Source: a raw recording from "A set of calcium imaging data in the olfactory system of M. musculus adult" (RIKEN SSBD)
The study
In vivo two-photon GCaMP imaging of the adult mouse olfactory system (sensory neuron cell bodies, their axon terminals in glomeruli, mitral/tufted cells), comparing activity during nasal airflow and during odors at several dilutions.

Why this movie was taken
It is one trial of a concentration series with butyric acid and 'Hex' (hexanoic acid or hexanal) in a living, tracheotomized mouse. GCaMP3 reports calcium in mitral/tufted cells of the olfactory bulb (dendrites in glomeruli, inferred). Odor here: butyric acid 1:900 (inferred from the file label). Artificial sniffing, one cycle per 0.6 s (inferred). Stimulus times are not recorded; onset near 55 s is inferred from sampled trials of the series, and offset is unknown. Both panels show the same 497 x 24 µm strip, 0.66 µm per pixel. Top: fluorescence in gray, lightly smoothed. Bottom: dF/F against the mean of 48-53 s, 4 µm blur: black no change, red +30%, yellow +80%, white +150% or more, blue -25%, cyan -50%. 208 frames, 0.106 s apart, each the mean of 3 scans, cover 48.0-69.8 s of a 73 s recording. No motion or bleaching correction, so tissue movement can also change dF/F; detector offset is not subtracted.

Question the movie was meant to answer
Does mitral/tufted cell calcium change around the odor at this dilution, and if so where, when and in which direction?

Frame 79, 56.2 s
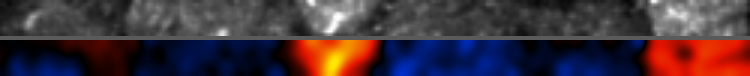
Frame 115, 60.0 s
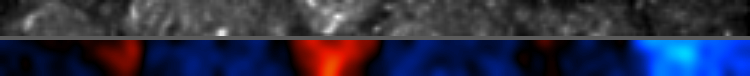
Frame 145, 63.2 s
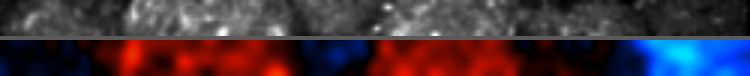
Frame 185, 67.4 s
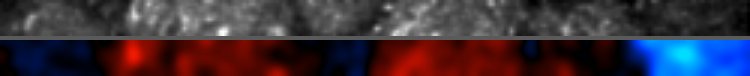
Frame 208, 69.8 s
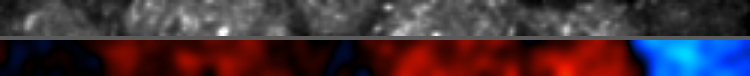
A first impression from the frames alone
Odor drives the end glomerulus for about 1.4 s, then silences it past odor end, which exposes a large tonic calcium level. Seen: the tuft jumps at 55.3 s, crosses the mean near 56.7 s, then stays about 25-35% below it without sniff pulses to 69.8 s, with an almost fixed spatial pattern. The former bright spot falls nearly 50%. The wedge, in the same tissue, follows every sniff and switches off cleanly at 61.5-62.2 s. Inference: the mitral/tufted cells here were tonically active before odor, so the silence removes ongoing drive as well as the odor response. Sensory neurons held in depolarization block or adaptation by a saturating ligand would explain the loss of both odor and airflow drive. Inhibition that grows with excitation is the main alternative, but it would have to last more than 8 s after the wedge stops. The summary reports nearly the same time course across a 27-fold dilution range, which suggests a very sensitive receptor.

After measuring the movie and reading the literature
Butyric acid briefly excites, then silences one glomerulus
In one mouse, in four of four trials, butyric acid made one smell-processing unit light up for about 1.4 seconds and then fall silent, losing even its normal response to each artificial sniff for the roughly 8 seconds still recorded after the odor ended, while in the one trial checked with another odor the same unit kept responding.

The cause is untested: no movie opened shows this glomerulus's sensory terminals, a GABA block or an odorless trial. What is seen is this. Mitral and tufted cell dendrites in this strip pulse with each artificial sniff. In the glomerulus at the right end, butyric acid gives one burst and then silence. In the main movie calcium leaves baseline at 55.3 s, peaks at +55%, crosses baseline at 56.8 s and settles about 35% below it. The wedge in the same frames pulses until about 61.7 s, so sniffing and odor were still arriving.

The sequence occurs in 4 of 4 butyric acid trials and not in the 1 'Hex' trial, where the same glomerulus is driven with full pulses. After the odor the remaining pulse is under 2% of normal in all four, and an added 5% pulse would have been found. Movement, focus, frozen frames and clipping do not explain it. Averaging and blur do not either, since neighbours pulse in the same frames. The excerpt ends before recovery.

The silence is not uniform. Small fixed spots keep an unpulsed signal until about odor end, and in the 1:8100 trial they re-brighten near 65 s. A large tonic level before odor is not shown: the pre-odor trough-to-peak ratio matches the sniff-driven wedge.

The best explanation, inferred at about 60%, is loss of drive from the glomerulus's own sensory neurons, by adaptation or depolarization block. It accounts for losing odor and airflow pulses together in one glomerulus and for one odor. Evidence against a simple version: the spots persist, the fall takes about a second, and timing shows no order with dilution. A second glomerulus is also excited by Hex and then partly suppressed to the end of that movie, so long suppression is not unique. Inhibition tied to excitation remains the main rival at about 25%. Lateral suppression of that neighbour in the butyric trials is milder and followed by rebound, though its mean does not fully recover within the odor.

A very sensitive receptor does not follow, because the wedge is equally flat across the labelled 27-fold range.

The nearest paper opened, PMC8059884, reports fast-adapting glutamate pulses at high concentration and suppression that often accompanies reduced glutamate. What I did not find there is near-complete loss of the airflow rhythm outlasting the odor by about 8 s. The source paper was unavailable and may plot these traces. Evidence is one glomerulus, apparently one mouse. Imaging its sensory terminals during the silence would decide.

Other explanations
1. Inhibition growing with excitation, inside this glomerulus, about 25%. For: falls below baseline; bulb output can adapt more than input (PMC8474650); G4 after Hex shows long partial suppression. Against: here it must be near complete, restricted to one glomerulus and last about 8 s after odor; lateral suppression of G4 in the butyric trials is milder (-0.09 to -0.12 at onset), with pulses partly back during odor (0.036-0.057 versus 0.064-0.071) and rebound after it (+0.14 to +0.18). Note that G4's mean does not fully recover within the odor (-0.02 to -0.09). Not excluded.
2. Mitral/tufted depolarization block or long after-hyperpolarization, about 8%. The unpulsed spots leave a version for a few dendrites; most of the tuft falls to the floor, against plain block.
3. Lingering odor (butyric acid is sticky, established knowledge) holding sensory neurons blocked: a variant of the main explanation, untested; would explain duration and flat dilution series.
4. Receptor-level inhibition by the odor itself, about 3%; excitation comes first, against.
5. Artefact, about 2%. Averaging 3 scans, the 4 µm blur and the 48-53 s reference could rescale the level but not erase pulses: the same processing shows pulses in neighbouring glomeruli in the same frames, and a 5% injected pulse is recovered. The excerpt does cut off recovery, so its duration is unknown. Movement, focus, bleaching and clipping: checks.

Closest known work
Nearest: PMC8059884 (opened). Higher concentration turns sustained glutamate pulses into highly adapting ones; suppressed mitral/tufted calcium often accompanies reduced glutamate, for which sensory adaptation is one stated cause. Same: rapid loss of drive. What is left as new, in the passages read: excitation followed by near-complete loss of both odor and airflow pulses that outlasts the odor by about 8 s, at four labelled dilutions.
PMC4585128 (opened): 30 s odor reduces later responses to about 70% at 1 min, recovered by 6 min, with intact nerve stimulation. Same: long-lasting, peripheral. Differs: partial, no below-baseline calcium reported in passages read.
PMC8369031 (opened): review; glomerular input reported as monotonic and tonic with one exception, Lecoq et al. 2009, in contrast to receptor-neuron somatic firing. Lecoq 2009 was not returned by a title search; cited by PMC4585128 as fast peripheral adaptation at high concentration. It may be closer than anything opened.
PMC8474650 (opened): output adapts more than input; 62/500 output measurements complex. Supports the rival.
PMC13116878 (opened): basal glomerular calcium partly driven by sensory neurons and airflow; removed by drug or plug rather than odor.
PMC5890244 (opened): strong ligand gives uniform excitation of sister cells across concentrations, first sniff only. PMC7335155, PMC5951802, PMC6175855: opened, little relevant in passages read.

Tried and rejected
Z-shift or movement. Clipping or too little sensitivity (injected-pulse test). Bleaching or damage: pulses are back to 0.110-0.122 at the start of all four butyric trials and present in Hex; recovery between trials rests on file order, which is assumed. Uniform lateral inhibition: milder and with rebound in neighbours. Wedge light leaking into the spots: they are punctate and unpulsed. Tonic baseline: trough/peak comparison did not separate it from summed pulses, and decay fits were too poor. Dilution-dependent timing: none seen. My first claim that neighbours' suppression recovers within the odor was too strong and is narrowed; long partial suppression of G4 after Hex was missed at first. The a check script stopped with an error before registration; redone in a check.

